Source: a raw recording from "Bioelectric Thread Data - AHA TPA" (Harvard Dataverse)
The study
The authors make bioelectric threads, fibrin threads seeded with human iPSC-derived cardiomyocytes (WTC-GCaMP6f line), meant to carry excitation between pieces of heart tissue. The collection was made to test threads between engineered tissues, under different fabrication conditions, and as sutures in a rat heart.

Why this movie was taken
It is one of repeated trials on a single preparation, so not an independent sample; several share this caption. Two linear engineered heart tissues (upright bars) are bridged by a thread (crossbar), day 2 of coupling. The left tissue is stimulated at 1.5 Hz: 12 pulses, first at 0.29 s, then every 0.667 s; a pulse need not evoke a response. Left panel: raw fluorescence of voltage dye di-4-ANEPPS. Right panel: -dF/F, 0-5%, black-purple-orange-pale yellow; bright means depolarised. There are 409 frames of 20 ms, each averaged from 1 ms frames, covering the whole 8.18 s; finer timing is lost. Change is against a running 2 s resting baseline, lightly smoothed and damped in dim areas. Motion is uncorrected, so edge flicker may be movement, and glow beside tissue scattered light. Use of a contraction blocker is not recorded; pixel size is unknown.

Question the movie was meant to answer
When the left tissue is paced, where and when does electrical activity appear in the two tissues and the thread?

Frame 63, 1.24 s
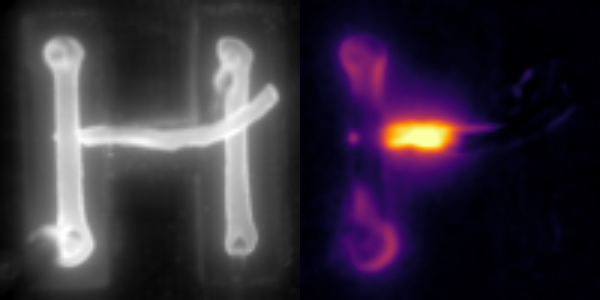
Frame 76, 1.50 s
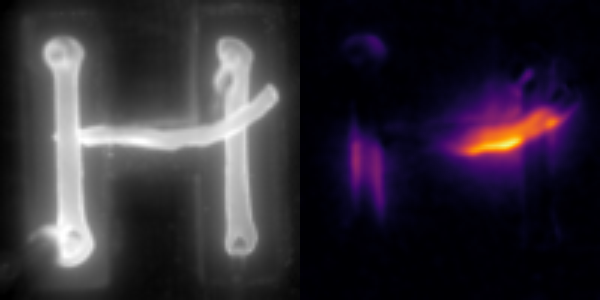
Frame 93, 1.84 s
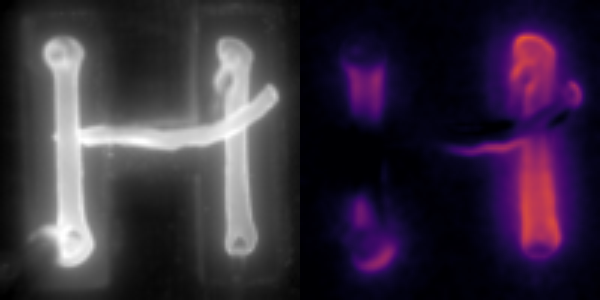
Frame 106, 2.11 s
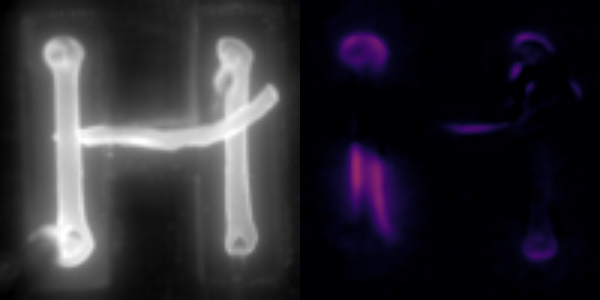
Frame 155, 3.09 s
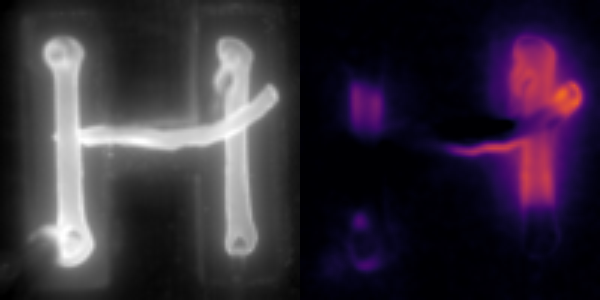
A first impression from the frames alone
The thread fires at the tail of the left-tissue wave, when its presumed source is recovering. At 5.13, 6.54 and 7.86 s the thread starts as a compact patch at the contact while the left band has mostly moved toward the upper end and muscle just below is dark. The lag of 0.22 to 0.25 s approaches the time the band spends at the contact. Simple charging of a sink would have little current left to work with. The possibilities are slow charging with almost no safety margin, a hidden slow path in the embedded thread, or excitation from muscle slightly above the contact. Each predicts a different hidden site and a different rate dependence.

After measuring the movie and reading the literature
Thread fires late, from one corner of contact
In one preparation paced at 1.5 Hz the heart-cell thread fires on only about every second beat, roughly a fifth of a second after the wave reaches it, starting at the one corner of the joint where neighbouring muscle is still switched on.

The tests that would settle the mechanism (stepped rates within one trial, 1 ms frames, depth imaging) cannot be run here. What follows is seen in one preparation.

A wave climbs the left tissue on every pulse. Across three 1.5 Hz trials the thread answered 17 waves and not the other 16. When it answers it is late: in 17 of 17 conducted beats, muscle beside it crossed half height 0.15-0.28 s before thread take-off, depending on row and beat. Contact muscle stays up for about 0.22-0.26 s. The first reader's observation holds.

The inference that the source has gone is half right. At take-off the lower contact has recovered to 0.56-0.39 of peak, but the upper edge is at 0.86-1.03 (medians). Blocked beats read at the same phase give similar values, so thread glow did not create this. In 17 of 17 beats the first rapid change is at the upper exit corner of the thread, and none of 16 blocked beats reaches the same threshold. The stub beyond the tissue fires later, which argues against an early path through the embedded thread, though deep cells could be missed.

A junction delay remains, since muscle level with the corner had been up for 0.17-0.205 s. In the unpaced trial the lag is about 0.075 s after 3-4 s of rest (3 beats) and 0.17 s after about 1 s (2 beats), against about 0.25 s at 1.5 Hz (arithmetic on). Two other beats there began at or above the contact and do not test this. Lag creeps up in 3 of 3 paced trials, mostly beyond the muscle's own slowing, and one expected response fails in 1 of 3. An equal lag in 045 did not precede a failure, and no reset was seen, so Wenckebach is only a resemblance. Thread-to-muscle lag at this contact is 0.05-0.07 s in 10 beats at 0.5-1 Hz, under different conditions.

A poorly coupled junction with little safety margin fits best; this is inference. One control counts against a purely muscle-limited account: blocked beats have nearly the same corner depolarisation, so thread or junction recovery must help choose which beats pass. Slow charging of the thread was not seen. Light or dye effects may add to the drift.

The record reports propagation but no delay or block, and no source paper was found. The nearest opened work is the rate-dependent step delay at the AV node; partly uncoupled cell pairs and 2:1 to 4:1 graft coupling are related. What is left as new is the engineered joint, the size of the delay and the mapped entry corner: a new example of a known kind.

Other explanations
- Thread or junction refractoriness governs delay and block (about 15%). For: blocked beats have nearly normal corner muscle and arrive about 0.2 s after thread half-repolarisation. Against as cause of the delay: conducted beats follow 1.35 s of thread rest, longer than the 0.9-1.0 s beats in 035, yet lag more. It probably contributes to the block.
- Hidden slow path in the embedded thread (about 10%). Against: first change is at the exit corner in 17 of 17 beats, and the stub fires afterwards. The mean map shows this later stub upstroke, so an equally bright earlier one should show. A few deep cells would be missed.
- Excitation only from muscle higher up, without junction delay (about 7%). Against: muscle level with the corner (y42-44) crossed half height 0.17-0.205 s before take-off.
- Imaging or averaging artefact (about 3%). Twenty-ms frames, smoothing, depth projection and glow can shift times by tens of ms and blur rows, and could hide a deep source; they cannot produce a 0.2 s lag in 17 of 17 raw single-beat traces.
- Light or dye toxicity, for the growing lag only. Not excluded.

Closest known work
- PMC10154624 (opened, passages read): nearest. Rabbit AV node, di-4-ANEPPS. Same: a step delay between two excitable tissues, longer at faster pacing, with Wenckebach block. Differs: native node, step delays 20-89 ms. Left as new: the same kind of behaviour at an engineered muscle-thread joint, with a delay comparable to the local muscle action potential and an entry corner seen on every conducted beat.
- PMC12740972 (opened, passages read). Cell pairs. Same: delay grows with junction resistance and with premature or fast pacing, then block. Differs: two cells; quoted delays of a few ms.
- PMC12477673 (opened, passages read). Engineered tissue in rabbit heart. Same: 2:1 to 4:1 coupling, delays 89 +/- 50 ms, one Wenckebach-like preparation. Differs: calcium signals, acute implant, no gap junctions inferred.
- PMC12089142, PMC6864514 (not opened; abstracts). Source-sink mismatch at Purkinje-muscle junctions and in engineered pacemaker nodes.
- PMC6004416 (not opened; abstract). Cardiomyocytes on fibrin microthreads, contraction.

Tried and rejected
- Colour panel not used for timing, since smoothing and clipping at 5% could shift edges.
- Muscle alone as the limiting factor: withdrawn after the blocked-beat control.
- Slow electrotonic foot in the thread: not separable from scattered muscle light.
- Second hump in contact muscle on conducted beats: not read as muscle re-excitation; timed like the buried thread and its glow.
- The automatic finder sometimes took this hump as the muscle upstroke, so times before take-off were measured instead. Row y32 values in a check are search failures and ignored.
- Contact rows in 035 contain thread signal, so muscle arrival was interpolated.
- Direct 1.5 Hz pacing of this thread was not available.

